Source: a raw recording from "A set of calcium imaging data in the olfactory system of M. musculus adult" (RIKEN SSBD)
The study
Two-photon GCaMP imaging in living adult mice, at several levels of the olfactory system, compares activity during nasal airflow (natural breathing, artificial sniffing or continuous flow) and during odors at several dilutions.

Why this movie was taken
It is one trial of a concentration series with valeraldehyde, benzaldehyde and blank trials, collected to compare odors and dilutions. This trial is labelled valeraldehyde 1:300 (inferred from 'Var300'). The mouse is tracheotomized, with artificial sniffing at one cycle per 0.6 s (inferred). GCaMP3 (brighter when calcium rises) is in mitral/tufted cells of the olfactory bulb, probably their dendrites in glomeruli (inferred). Both panels show the same 437 x 24 µm strip, 0.66 µm per pixel. Top: gray fluorescence, fixed contrast, lightly smoothed. Bottom: dF/F against the mean of 48-53 s, 4 µm blur: black no change, red +30%, yellow +80%, white +150% or more, blue -25%, cyan -50%. 207 frames, 0.106 s apart, each the mean of 3 scans, cover 48.0-69.9 s of a 73 s recording. Stimulus times were not recorded; odor onset is put at about 55 s by inference from sampled trials of the series, and offset is unknown. No motion or bleaching correction; detector offset not subtracted.

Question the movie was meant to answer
Does mitral/tufted calcium signal change around the odor period, and if so where in the strip, when, in which direction, and with any relation to the sniff cycle?

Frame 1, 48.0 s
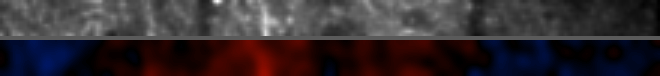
Mitral and tufted cells, the output neurons of the olfactory bulb, are resting between odors here, with mild ongoing activity that differs from place to place. Each cell normally sends an apical dendritic tuft into one glomerulus, where axons from sensory neurons sharing one receptor release glutamate onto it. Periglomerular and short-axon cells can inhibit that input, so an odor can excite some glomeruli and suppress others. Airflow alone can also drive the pathway, partly because olfactory sensory neurons are mechanosensitive, and in this tracheotomized mouse a pump sets that rhythm, about one sniff per 0.6 s. The trial asks what valeraldehyde adds to it.

GCaMP3 fills a mottled neuropil, probably dendritic tufts, crossed by one bright process and broken by dark gaps that may be vessels or borders between glomeruli. Calcium signal around the bright process is slightly above its 48–53 s mean, roughly 10–15%, while the neuropil at one end and beyond the dark gap toward the dim end sits about 3–5% below. As this frame belongs to the baseline window, these departures are pre-odor fluctuation: perhaps one phase of sniff-driven activity, perhaps spontaneous firing, or slight brain movement. A single frame cannot separate these.

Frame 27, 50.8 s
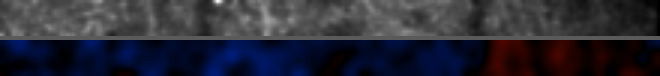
Before any odor, the mitral/tufted dendrites are pulsing at the sniff rhythm in at least two groups with opposite timing. The neuropil around the bright process, out to the far dark gap, peaks at 48.5, 49.2, 49.8 and 50.3 s, about 0.6 s apart, swinging roughly 10% either side of its mean, and is in a trough now. Beyond the gap the signal runs the other way at about a quarter of that size, while the opposite end shows only small, irregular swings of about 5%.

Pumped airflow is therefore probably driving this input, with glomeruli peaking at different sniff phases because of receptor type and local inhibition, as other bulb recordings show. The structures stay in place to within about half a micron, arguing against large sideways movement, and the same rhythm runs through a blank trial, but a tilt in depth could also produce opposite changes. The falls are quick but within GCaMP3's reach, since its half-decay after a short spike burst is about 0.2 s in cortical slices (PMC3465963). A valeraldehyde response must stand out above these swings.

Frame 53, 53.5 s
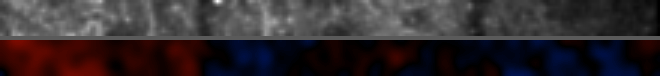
The dendrites are still in pre-odor activity, and the neuropil at the brighter end now shows its own, slower timing. It rises to about 10–13% above baseline on average, up to 20% locally, at 51.2–51.7 s, falls below it by 52.1 s, stays near or under the mean until 53.1 s, and is about 9% up now. The neuropil around the bright process keeps the sniff rhythm, with peaks at 51.0, 51.5, 52.1 and 53.3 s and a weak one at 52.7 s that only reaches baseline. Neuropil across the first dark gap largely skips the 51.5 s pulse, so neighbouring glomeruli do not always share a sniff's input. Beyond the far dark gap, weak changes tend to oppose it.

So the brighter end is better read as weakly coupled to the sniff, with its larger rises about 2 s apart, than as a glomerulus at a fixed sniff phase. Spontaneous firing or drifting local inhibition could pace it. The rise now stops at the first dark gap, consistent with separate glomeruli. The brain does shift sideways by about 0.9 µm near 52.7 s, but no strong pulse accompanies it. Nothing exceeds the earlier swings much, so there is no odor response yet.

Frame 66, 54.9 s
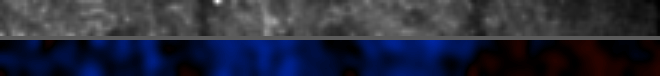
The mitral/tufted dendrites are still swinging around baseline, with no odor response yet. The neuropil around the bright process is low at 53.7 s, raised about 8% at 54.0 s, low at 54.3 s, raised about 10% at 54.6 s and low again at 54.9 s. This alternation keeps the 0.6 s rhythm, as sniff-driven input would give. Beyond the far gap, weak rises of a few percent near 53.7 and 54.3 s coincide with those lows, again suggesting opposite timing.

The brighter end does not follow the middle: it drifts from about 9% above baseline to 7% below by 54.3 s and stays low through the middle's 54.6 s pulse, so its input or its local inhibition is paced differently.

Some of the swing may not be calcium. The tissue shifts sideways by about 0.8 µm as the middle brightens at 54.6 s, though it stays nearly still during other pulses. Brain movement, perhaps from the mouse's own tracheal breathing, may therefore contribute at times. A blank trial with less than half that shift pulses just as strongly, so movement is not the main cause.

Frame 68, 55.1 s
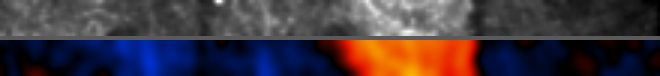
One group of mitral/tufted dendrites has abruptly become strongly active, probably the first sniff of valeraldehyde reaching a sensitive glomerulus. Neuropil next to the far dark gap goes from slightly below baseline at 54.9 s to about 10% above at 55.0 s and 45–60% at 55.1 s, far beyond any earlier swing. Curved processes brighten in place, so this is calcium entry, not movement. Glutamate from sensory axons probably drives a burst of spikes that opens dendritic calcium channels.

The active zone, about 80–90 µm wide, is glomerulus-sized and stops sharply at the gap. Neuropil around the bright process stays about 10% low, so that whole middle stretch is not one group: it probably holds at least two glomeruli. Neuropil across the first dark gap, at about 13% low, is already a little deeper than any earlier trough, so suppression may be starting there.

The rise begins about half a cycle after the last shared peak at 54.6 s, when the next sniff's input would be arriving. In a blank trial this zone shows no such rise, so odor is the likely cause, although the stimulus time was not recorded.

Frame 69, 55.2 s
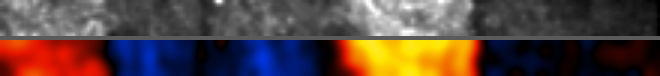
A second group of mitral/tufted dendrites has joined, probably in another glomerulus reached by the same sniff. Neuropil at the brighter end goes from slightly below baseline to about 25% above on average, 40% locally, within one 0.1 s frame. Its puncta brighten roughly in place, favouring calcium entry over sideways movement. The rise starts 0.1–0.2 s after the first glomerulus's, and stops sharply about 70 µm in. Weaker receptor binding, slower sensory input or early local inhibition could explain the lag. This is about twice its largest pre-odor swing; however, a blank trial also raises this end by 15–20% within half a second, so some of it may reflect the valve, flow or residual odor.

The first glomerulus climbs further, to about 70%, but more slowly than in the preceding step, as if its burst of calcium entry is easing while GCaMP3 catches up.

Dendrites between them are about 10–15% below baseline just when their next sniff pulse is due, so they are probably missing it. Lateral inhibition from periglomerular or short-axon cells is possible, as is weaker sensory input. Beyond the far gap, little changes.

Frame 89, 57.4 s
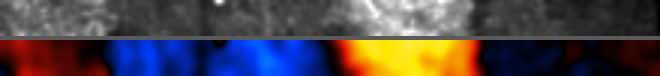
Mitral and tufted cells now show a sustained, opposing response, probably to valeraldehyde: two groups are excited while dendrites between them are suppressed. The glomerulus beside the far gap stays about 60–95% above baseline and pulses with each 0.6 s sniff, peaking at 55.8, 56.3 and 56.9 s with troughs at 56.0, 56.6 and 57.2 s. GCaMP3's decay bridges the troughs.

The brighter end strengthens to nearly 80% by 55.9 s, far beyond its pre-odor swings and the blank's rise. It too pulses, at 73% near 56.4 s and 48% near 57.0 s, and sinks to about 10% at 57.4 s, a sniff trough on a falling response. Adaptation or growing inhibition could explain the decline.

The dendrites between stay low throughout, 12–20% on average and 25–30% on the bright process, with their pulses cut to about a third. Neuropil across the first dark gap also drops by about 10% in a blank trial, so only the suppression around the process looks odor-specific. Lateral inhibition could silence their ongoing firing; but in other recordings suppressed mitral/tufted calcium nearly always comes with reduced glutamate input (PMC8059884), so weaker sensory drive is at least as likely. Bleaching is unlikely, because neuropil beyond the gap keeps its mean, though its faint opposing pulse nearly disappears.

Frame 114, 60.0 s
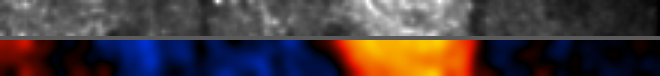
The two excited groups of mitral and tufted dendrites are parting: one glomerulus is losing its response while the other largely keeps it. The brighter end still answers each sniff, but its peaks shrink from about 26% at 57.7 s to 17% at 58.2 s and 8% at 58.8 s, with troughs falling below baseline from 58.5 s; at 60.0 s only the outer part rises, to about 13%. The 57.4 s drop was thus a sniff trough on a steady decline. Weaker receptor drive, adaptation or growing inhibition could explain this.

The glomerulus beside the far gap pulses with every sniff, dipping at 57.8, 58.4, 59.1 and 59.6 s. Its peaks decline from about 80% at 57.6 s to 60% by 60.0 s and its troughs from 52% to 38%. Valeraldehyde probably still reaches it, while receptors adapt or inhibition builds.

Dendrites between stay about 10–20% low, least at 60.0 s, and the bright process begins to show small sniff-timed lifts from 58.2 s without reaching baseline. Their suppression outlasts the brighter end's excitation, so that glomerulus is probably not its main source.

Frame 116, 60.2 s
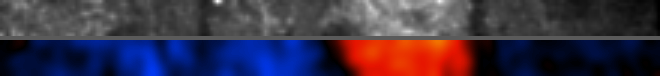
The mitral/tufted dendrites pass together through a sniff trough that leaves less signal behind than before. The glomerulus beside the far gap falls from about 56% above baseline to 41% and then 33%, its lowest level since the response built up. This comes 0.6 s after the 59.6 s trough of 38%, so the phase fits the sniff rhythm. The speed is plausible for GCaMP3 decay if firing nearly pauses, and the sinking level suggests weakening drive: adaptation, stronger inhibition or valeraldehyde clearing. The next sniff should help separate a deep trough from odor offset.

The brighter end loses its partial return and drops about 5% below baseline, while the dendrites between sink to about 15–18% low, so their suppression is not simply lifting as 60.0 s suggested: that rise was one small pulse. Neuropil beyond the gap hardly changes. A small depth shift of the brain could add, but the large loss in the active glomerulus is probably mostly calcium.

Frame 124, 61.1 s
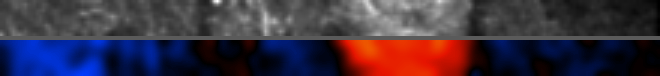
The glomerulus beside the far gap still receives sniff-timed input, but the drive is fading. Its mitral/tufted dendrites climb from 33% above baseline to about 57% by 60.4 s, so the 60.2 s low was a deep trough rather than the end of the response. They fall to 34% by 60.8 s, reach only 42% at 61.0 s and are down to 31% at 61.1 s. That sniff probably delivers less valeraldehyde or meets adapted receptors.

At the brighter end, only the outermost dendrites rise, to about 10% at 60.5–60.6 s, before the whole end sinks to about 15% below baseline.

Around the bright process, suppression eases slightly at 60.5 s, returns, then lifts in 0.1 s to near baseline at 61.1 s, together with the neuropil across the first gap. Other trials in this series, the blank included, show that neuropil's release between 61.1 and 61.5 s, so odor delivery probably ends about now and sniff-driven input is re-emerging. The opposite changes at 61.1 s could also include a slight tilt of the brain, but the shared timing across trials makes a stimulus change likelier.

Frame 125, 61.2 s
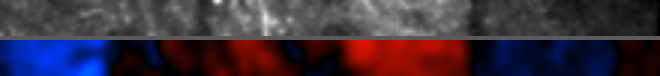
The dendrites around the bright process are escaping suppression, as their ongoing sniff-driven firing returns while the odor response beside them fades. In one 0.1 s frame their GCaMP3 signal goes from slightly below baseline to about 7% above, 12% on the process itself, the first clear rise above baseline there since the odor response began, and similar in size to their pre-odor pulses. The neuropil across the first dark gap, held 13–17% low until 61.0 s, returns to baseline in the same two frames, so more than one glomerulus is probably released together.

The glomerulus beside the far gap drops from about 31% to 18%, past its weak 61.0 s peak. Less lateral inhibition from it could release its neighbours, but in the 1:100 trial the middle is released near 61.4 s while this glomerulus still pulses at 20–50%. The end of odor delivery itself, restoring sensory input, is therefore the better explanation.

The brighter end sinks further, to about 16–20% low, stopping sharply at its usual border, consistent with inhibition or lost drive outlasting its excitation. A slight brain tilt could contribute; a repeat next cycle would favor true recovery.

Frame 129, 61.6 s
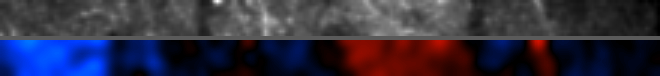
The dendrites around the bright process are in the trough between sniffs, not back under lasting suppression. Their rise fades by 61.3–61.4 s, falls to about 9% below baseline by 61.5 s, no deeper than their pre-odor troughs, and begins to lift at 61.6 s. A sniff-timed pulse after release fits, and the next peak would be due near 61.8 s.

The glomerulus beside the far gap dips to about 13%, regains only 21% at 61.4–61.5 s, then slips to about 12%. Its input is still pulsing, but weakly. The brighter end sinks to about 23% low without pulsing, so its suppression or loss of ongoing drive persists.

Beyond the far gap, one thin process brightens over about 0.3 s, reaching about 20% at its core while its neighbours stay flat or slightly low. A faint trace of it was already in place, and the same process brightens at a similar time in the 1:100 valeraldehyde trial. Firing in a single mitral or tufted cell as the odor leaves, with calcium entering its dendrite, is therefore likelier than a depth shift bringing it into focus.

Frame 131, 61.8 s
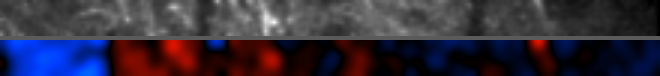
The dendrites around the bright process fire again on schedule, so sniff-driven activity has returned there as pulses. Their GCaMP3 signal climbs from slightly below baseline at 61.6 s to about 13% above by 61.8 s, over 20% at its brightest, one 0.6 s cycle after the 61.2 s rise. Neuropil across the first dark gap joins fully this time, also at about 13%, brightest in scattered processes. This is the repeat that favors true recovery.

The glomerulus beside the far gap falls to baseline, keeping about 10% only along its inner edge. Its odor-driven input has probably nearly stopped, although the next sniff could still raise it. Weakening lateral inhibition would fit both changes, but so would the end of an odor that excited one glomerulus and suppressed its neighbours. A small depth shift may contribute.

The brighter end stays about 20% low. The thin process beyond the gap holds its signal at about 20%, as sustained firing in one cell would allow.

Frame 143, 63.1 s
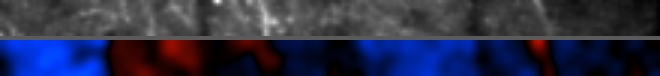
The glomerulus beside the far gap receives one or two more weak sniff-timed inputs before its valeraldehyde response ends. Its mitral/tufted dendrites rise to about 9% at 62.0 s, fall just below baseline by 62.2 s, lift faintly at 62.7 s without reaching it and sink to about 13% low by 63.1 s. So input had not quite stopped at 61.8 s. The final dip could reflect lingering inhibition or less ongoing firing.

Around the bright process, dendrites are low at 62.0 s, raised up to 26% at 62.4 s, low at 62.7 s and raised about 11% at 62.9–63.0 s, keeping the 0.6 s rhythm in roughly opposite phase to the fading glomerulus. Pulsed sniff activity is therefore re-established there. Brain movement may add to the falls, but equally fast ones occur in a blank trial that barely moves.

The brighter end stays about 20–23% low without clear pulsing, suggesting lasting suppression or lost drive. The thin process does not pulse; it holds near 20% until about 62.8 s and then begins to decline slowly, which fits sustained firing that is easing.

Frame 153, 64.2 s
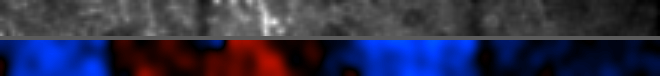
The odor response has now reversed: both groups of mitral/tufted dendrites that were excited are held below baseline, while those suppressed between them pulse again. The glomerulus beside the far gap sinks from about 13% to 20% low and stays there without pulsing, within the borders of its earlier excitation, so its 63.1 s dip was not just a trough. Lingering inhibition, adapted receptors or weakened transmitter release could have removed its ongoing firing. The brighter end stays about 13–20% low; the others' recovery argues against general bleaching.

The dendrites around the bright process and across the first gap peak at 63.5–63.6 s and 64.2–64.3 s, one sniff cycle apart, reaching about 26% and 17% on the process and 5–15% in the neuropil, with lows near baseline between. Sniff-driven input probably paces them; movement may add.

The thin process fades in place, back to baseline by 63.6 s, about 2 s after it lit up, as calcium decay in one cell would. A round profile nearby was visible throughout, so it does not signal a new focal plane.

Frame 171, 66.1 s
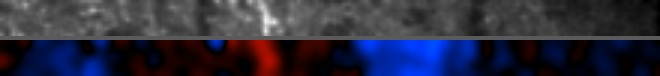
The glomeruli are recovering from the probable valeraldehyde response at different rates. Dendrites around the bright process and across the first gap have settled back into steady sniff-timed activity. They peak near 64.2, 64.8, 65.4 and 66.0 s, about 12–21% above baseline on the process and 2–12% in the neuropil, and sink to slightly below it in between, much like their pre-odor swings. Because these peaks neither grow nor fade steadily, a continuing rebound from inhibition is unlikely.

The brighter end may be starting to regain its ongoing firing. It stays about 15% low, eases briefly at 65.5 s, drops again, then one sniff cycle later at 66.1 s lifts to about 6% low, with its outermost dendrites near baseline. Returning sniff input as inhibition wanes could explain this, but another cycle must confirm it.

The glomerulus beside the far gap stays about 20% low, its former 13% sniff swing cut to about 2%, so the dendrites that responded most strongly show the most persistent depression. Movement at the sniff rhythm should have kept modulating it, so the neighbours' pulses are probably mostly calcium. Lasting inhibition, adapted receptors or weakened release all fit the depression.

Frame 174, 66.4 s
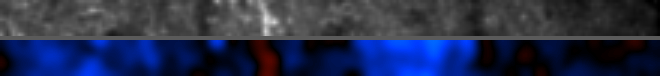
The mitral/tufted dendrites in the middle pass through the trough between sniffs on schedule, so their input is still pulsed. On the bright process, GCaMP3 signal falls from about 16% above baseline at 66.1 s to 5% below by 66.3 s, with the neuropil around it about 9% low. Neuropil across the first dark gap keeps sinking to about 9% low at 66.4 s.

The bright process lifts first, to about 6% at 66.4 s, with the neuropil around it following. With its last peak at 66.0 s, the next is due near 66.6 s, so this is probably the beginning of the next pulse. The sharp process may lead because calcium rises fastest in one dendrite, or simply because it has the largest swings.

The brighter end gives back most of its easing, settling about 10–14% low, still less depressed than its earlier 15–20%. Ongoing firing may be returning there weakly; the next peak will test that.

The glomerulus beside the far gap stays about 20% low without pulsing, so its post-response depression persists.

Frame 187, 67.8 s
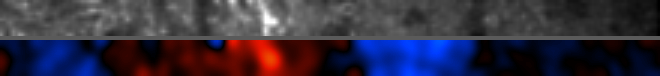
Sniff-driven input keeps the middle mitral/tufted dendrites pulsing, while both formerly excited groups remain depressed. On the bright process, GCaMP3 signal is raised by about 17–20% at 66.6 and 67.2 s and 28% at 67.8 s, over 40% at its brightest, with returns to baseline or slightly below near 66.9 and 67.5 s. Neuropil on both sides of the first dark gap joins more weakly. These times fit a 0.6 s rhythm; one stronger pulse does not establish growing excitability.

The bright process's lift at 66.4 s continues to 66.6 s, so it was the start of the next pulse rather than a firing phase of its own.

The glomerulus beside the far gap holds about 19% low without pulsing, its border sharp against the swinging tissue. This makes movement alone a weaker explanation and favours locally lost firing, through inhibition or reduced input. The brighter end stays mostly 10–16% low and shows no clear lift at 66.6 s, but eases by about 5 points near 67.2 s and again by 67.8 s, close to the middle's peaks, so weak sniff-timed input may be returning there.

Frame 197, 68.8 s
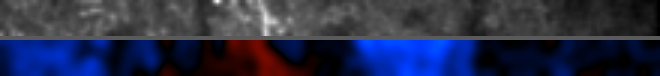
The mitral/tufted dendrites around the bright process keep pulsing at the sniff rhythm while both formerly excited groups stay depressed. On the process, GCaMP3 signal falls from 28% above baseline at 67.8 s to slightly low by 68.1 s, returns to about 20% at 68.3–68.4 s, sinks by 68.6 s and lifts to about 11% at 68.8 s, possibly the start of the next pulse. Neuropil across the first gap joins the 68.4 s pulse weakly but not yet this lift. The stronger 67.8 s pulse was not the start of a growing trend.

The brain does move a little: a bright spot at the tissue edge appears at 68.0 s, is gone by 68.2 s and is back by 68.6 s, roughly the same period. But it is absent at the 67.8 and 68.4 s peaks and present in the 68.6 s trough, so this movement does not simply make the pulse, and sideways shifts stay below half a micron. Sniff-driven calcium remains the better reading.

The glomerulus beside the far gap holds about 19% low, and the brighter end 8–14% low with small lifts near 67.9 and 68.4 s, so lost input or lasting inhibition remains likely, perhaps easing at that end.

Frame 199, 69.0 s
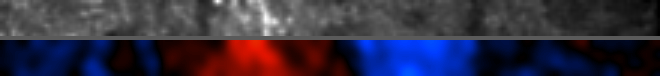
The lift at 68.8 s was the start of the next pulse: the mitral/tufted dendrites on the bright process climb to about 23% above baseline at 68.9–69.0 s, roughly one 0.6 s cycle after the 68.4 s pulse. The rise is strongest on the process first, then fills the neuropil beside it to about 15%, while the neuropil across the first gap barely reaches baseline, as sniff-timed input shared unequally between neighbouring dendrites would do.

The bright spot at the tissue edge stays in place while the signal doubles. It was also present in the 68.6 s trough, so the movement it reports does not simply produce the pulse, though depth shifts may still add.

The brighter end eases from about 14% to 6% low at 69.0 s, again near the middle's peak, perhaps weak returning input. The glomerulus beside the far gap holds about 19% low, unmoved by this sniff.

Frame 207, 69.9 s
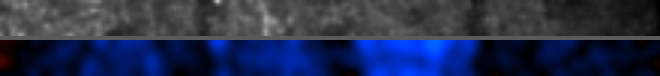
The mitral/tufted dendrites around the bright process complete one more sniff cycle, while the strongest odor responder ends the movie still depressed. On the process, GCaMP3 signal falls from 23% above baseline at 69.0 s to near baseline at 69.3–69.4 s, returns to about 16–19% at 69.5–69.6 s and drops to about 12% low by 69.9 s.

The bright spot at the tissue edge is present at the 69.0 s peak, missing at the 69.6 s peak and partly back in the 69.9 s trough. Brain movement therefore recurs at a similar rhythm without keeping the pulse's phase. This favours sniff-driven calcium, and a blank trial shows falls as fast as the last one with hardly any movement.

At the brighter end, only the outermost dendrites rise above baseline, to about 8% near 69.7–69.8 s, just after the middle's peak. That resembles their late timing before odor and may mark partial recovery.

The glomerulus beside the far gap stays about 18–20% low without pulses, more than six seconds after its response ended, so lasting inhibition or reduced input probably persists.

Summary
Mitral and tufted cells receive glutamate from sensory axons in glomeruli, while local interneurons can inhibit them and the axons that drive them. Before odor (48.0-54.9 s), GCaMP3 in their dendrites pulsed at the 0.6 s sniff rhythm from the first dark gap's near side to the far gap, by about 5-15% either way. Neuropil beyond the far gap pulsed faintly in opposite phase, and the brighter end drifted more slowly.

At 55.0-55.1 s, probably with the first valeraldehyde sniff, a glomerulus-sized zone beside the far gap became active. The brighter end joined by 55.2 s. They peaked near 95% and 80% above baseline, pulsing with each sniff, while dendrites between them stayed about 10-20% low, 30% on the bright process. Beyond the gap the mean barely changed, but the faint pulse nearly vanished.

The brighter end declined from about 56.5 s and fell to about 20% low from 61 s. The stronger zone's peaks shrank steadily to 60% by 60 s, dropped quickly after 61 s and crossed baseline near 62 s. At 61.1-61.2 s the middle abruptly resumed pulsing. The strong zone then stayed about 20% low, almost without pulses, until 69.9 s. The brighter end eased partially, with weak sniff-timed lifts.

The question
The movie answers this largely. Signal clearly changes around the inferred odor period. It rises beside the far gap from 55.0 s and at the brighter end from 55.2 s, and falls between them until about 61.1 s (frames 55.2-61.0 s). Both excited zones later drop below baseline (63.1-69.9 s). The abrupt release near 61 s, seen between 61.1 and 61.5 s in the other trials checked, suggests a stimulus of about 6 s.

A sniff-rate relation is clear, although no sniff or valve record exists: the middle repeats every 0.60 s before and after the response, and the strong zone peaks every 0.6 s from 55.8 to 62.0 s. Movement is not the main source: a blank trial with little shift pulses equally, and the strong zone stops pulsing after the response while its neighbours continue. The blank shows no rise in the strong zone and no lasting suppression around the process, so these are odor effects. It does show a 15-20% rise at the brighter end and a 10% drop across the first gap, so small parts of those responses are not specific to valeraldehyde.

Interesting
1. The strongest responder stays about 20% low for over six seconds, without visible pulses. Inhibition, reduced sensory release or receptor adaptation could silence its ongoing firing. I am confident of the depression, since neighbours recover and the blank lacks it, but not of its cause. In other mice, habituation after 30 s of odor reflects reduced sensory input (PMC4585128). Imaging sensory-axon calcium or glutamate release, with GABA-B blockade, would test this.

2. The middle loses its pulses during the response and regains them within 0.2 s near 61.1 s. Lateral inhibition from the strong zone alone is doubtful: in the 1:100 trial the middle is released near 61.4 s while that zone stays excited until about 65 s. Suppression of sensory input by the odor, or inhibition from glomeruli outside the strip, fits better; elsewhere, suppressed mitral/tufted calcium nearly always accompanies reduced glutamate (PMC8059884). Confidence is good for the timing and low for the cause. Imaging glutamate on these dendrites while silencing short-axon or periglomerular cells would test it.

3. The brighter end starts 0.1-0.2 s later and fades earlier, although both zones meet the same sniffs. Weaker receptor affinity or stronger local inhibition could explain this. Confidence is moderate, with one trial per dilution. In the 1:100 trial this end stays excited until about 61.5 s and the lag is about 0.1 s, as affinity would predict, but repeats are needed.

4. A thin process beyond the far gap lights up at 61.6 s and fades by 63.6 s, just after the probable odor offset. It does so at a similar time in the 1:100 trial, so an offset response of one cell is likelier than a focus shift. Confidence is moderate; repeats with volumetric imaging would test it.

